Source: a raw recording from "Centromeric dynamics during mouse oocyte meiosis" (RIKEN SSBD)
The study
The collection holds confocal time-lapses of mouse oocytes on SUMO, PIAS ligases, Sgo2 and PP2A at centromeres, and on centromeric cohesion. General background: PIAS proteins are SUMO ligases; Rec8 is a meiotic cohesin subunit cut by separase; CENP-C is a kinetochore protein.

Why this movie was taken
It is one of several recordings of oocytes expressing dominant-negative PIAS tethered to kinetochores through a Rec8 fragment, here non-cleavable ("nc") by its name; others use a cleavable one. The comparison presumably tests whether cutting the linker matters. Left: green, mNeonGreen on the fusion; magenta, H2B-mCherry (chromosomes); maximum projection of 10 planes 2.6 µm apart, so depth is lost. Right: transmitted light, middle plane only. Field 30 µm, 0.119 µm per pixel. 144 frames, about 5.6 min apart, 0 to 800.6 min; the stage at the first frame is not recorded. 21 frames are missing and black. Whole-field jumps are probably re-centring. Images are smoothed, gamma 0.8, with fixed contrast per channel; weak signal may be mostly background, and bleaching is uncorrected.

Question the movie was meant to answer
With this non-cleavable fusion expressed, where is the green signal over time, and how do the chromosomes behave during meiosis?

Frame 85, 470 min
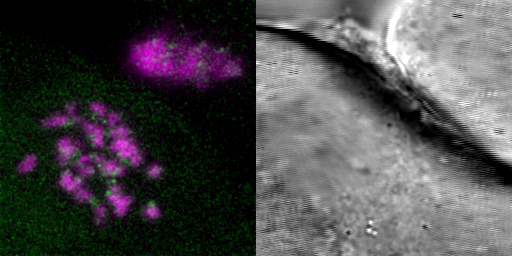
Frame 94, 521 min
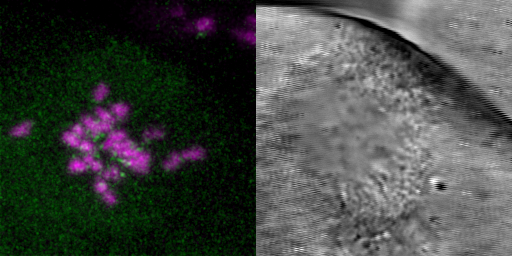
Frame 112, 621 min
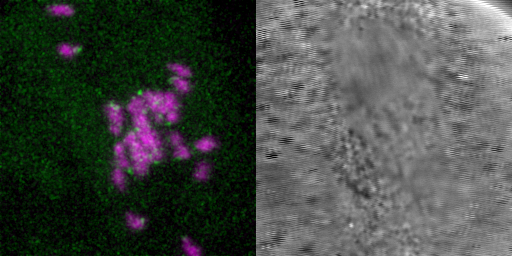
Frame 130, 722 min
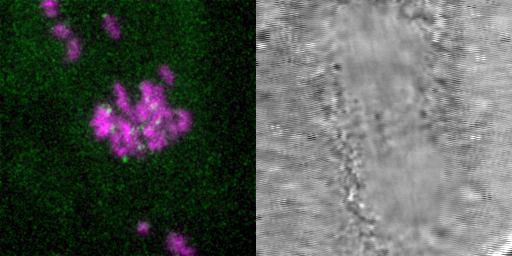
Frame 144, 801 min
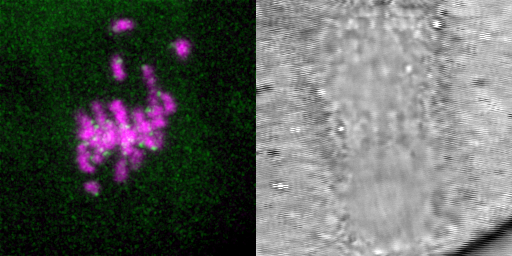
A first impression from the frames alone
Long-lasting meiosis II scatter of small bodies, probably single chromatids. Frames: small bodies, many with one visible focus, leave the core from 521 min, reach both sides by 549-621 min and remain at 801 min. The notes give each about 3-4% of the set's H2B, below an average sister pair (5%). Knowledge: single chromatids cannot biorient. Inference: centromeric cohesion was lost early in many chromosomes, possibly because a persistent PIAS block impairs Sgo2-PP2A protection. Only one of two other nc siblings keeps outliers and one cleavable sibling scatters, so the link to this linker is weak.

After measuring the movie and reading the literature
Thin chromosome bodies scatter in meiosis II
In one mouse egg, up to eight small, thin chromosome bodies lie scattered outside the main group for over five hours of the second division; their shape suggests that some are single sister strands that parted too early, but they were not counted directly.

The test that would settle this, counting chromatids and sister kinetochores on spreads, cannot be run on these data. Its nearest substitute, counting bodies early in meiosis II, came out unhelpful: 17-28 bodies depending on settings, against 20-28 in a compact sibling and 40 if every sister pair had parted.

What is seen is clear. After the first division a mouse egg should hold 20 sister pairs aligned on the second spindle. Here small bodies leave the group from about 476 min, on average 4.9 and up to 8 per frame, with at least 3 out in 90% of 58 frames, on both sides of the core; 4 are still out at 801 min. No body was tracked, so lasting scatter of the population is shown, not of each body. Projection and smoothing cannot create separated bodies, but they hide some near or below the core, blur widths and compress the core's signal, which inflates the outliers' share. Bodies also leave the field, so counts are minima.

What the bodies are is inferred. At equal H2B share they are thinner and longer than sister pairs in the one compact sibling (for example 1.75 x 2.92 against 2.01 x 2.47 um), as expected of single strands of larger chromosomes. Against this, the width gap is under one pixel at half maximum, their mass is 0.6-0.7 of a mean pair rather than 0.5, and the compact sibling's few detached bodies are also small. The single focus is no test, since intact pairs show it too. I hold that at least some are single chromatids (about 65%); that most are is even odds. Misaligned small pairs remain a serious rival.

Timing and cause are weaker still. Anaphase I shows 32-56 bodies depending on settings, compatible with 40 pairs but not excluding parted sisters moving together. So failed Sgo2-PP2A protection is neither supported nor excluded. All six movies carry the PIAS block, so its effect is untested. The linker idea came out against: strong scatter in 1 of 4 non-cleavable and 1 of 2 cleavable oocytes, mild in 2 non-cleavable, nearly absent in one of each.

Live scattering of single chromatids after Rec8 loss in mouse eggs is in print (PMC9858517), and a 2025 paper cites Ding et al. 2018 for PIAS/SUMO keeping pericentromeric cohesin after anaphase I (PMC12436617). That Ding et al. is the source is recalled, not verified. The likely meaning is the effect that the experiment was designed to test; nothing new is established.

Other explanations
1. Intact small dyads that fail to align (about 30%). For: the smallest 40% of control dyads carry 3.9%, overlapping the outliers; outlier mass is 0.6-0.7 of a mean dyad; the compact sibling also detaches small bodies. Against: share-matched control dyads are shorter and wider, though from one cell and partly cut by watershed.
2. Mixture of chromatids and misaligned dyads: quite possible, and included in 'at least some' above.
3. General spindle failure, light damage or culture damage. For: no uninjected control; a cleavable oocyte scatters too. Against: the nc sibling 160701_L7 stays compact (at least 3 detached in 4% of frames). It could also coexist with 1 or 2.
4. Early anaphase I from unaligned bivalents (about 330 min, no tight plate seen) as upstream cause: untested. In Mps1 deltaN oocytes early anaphase I did not give single sisters (PMC5612927).
5. Non-cleavable linker as cause: came out against. Strong scatter in 1 of 4 nc and 1 of 2 cleavable oocytes. Incomplete loss of the cleavable fusion could explain L16, but contrast scaling per movie forbids comparing levels.

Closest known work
Nearest opened: PMC9858517 (passages). Live H2B movies of mouse eggs with partial Rec8 degradation: single chromatids separate, scatter and often realign. Same: appearance. Differs: direct Rec8 loss at metaphase II, 3 h of observation, no PIAS block.
PMC12436617 (passages): cites Ding et al. 2018 for the PIAS/SUMO role after anaphase I; itself shows single sisters at metaphase II when separase escapes cyclin B1 inhibition. Same: cohesion lost between divisions. Differs: separase mutant, spreads.
PMC5612927 (passages): single sisters after Mps1 inhibition, through loss of Sgo2 protection.
PMC3149067 (abstract only): chromatid scatter in prolonged mitotic metaphase.
PMC8629431 and PMC8013787 (opened by word search): no match for SUMO, PIAS or Ding. PMC9656630 (opened by word search): the passages returned did not discuss them.
Left as new: nothing established; only the oocyte-to-oocyte variation, which six movies cannot explain.

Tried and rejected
Corrected from my first version: I dropped 'exchange sides', because no body was tracked; 'half-thick', because the width ratio is 0.78 (0.88 at half maximum against all control dyads); and the firm claim that sisters were together at anaphase I, because the count varies from 32 to 56 with settings. I lowered 'most are single chromatids' from 75% to 50%.
Foci per body: fails its control. Body count in early MII: does not separate main from control clearly (17-28 against 20-28). H2B share alone: confounded by small chromosomes. Mann-Whitney p = 2e-6: pseudoreplicated, not relied on. Green level between cells: contrast set per movie.

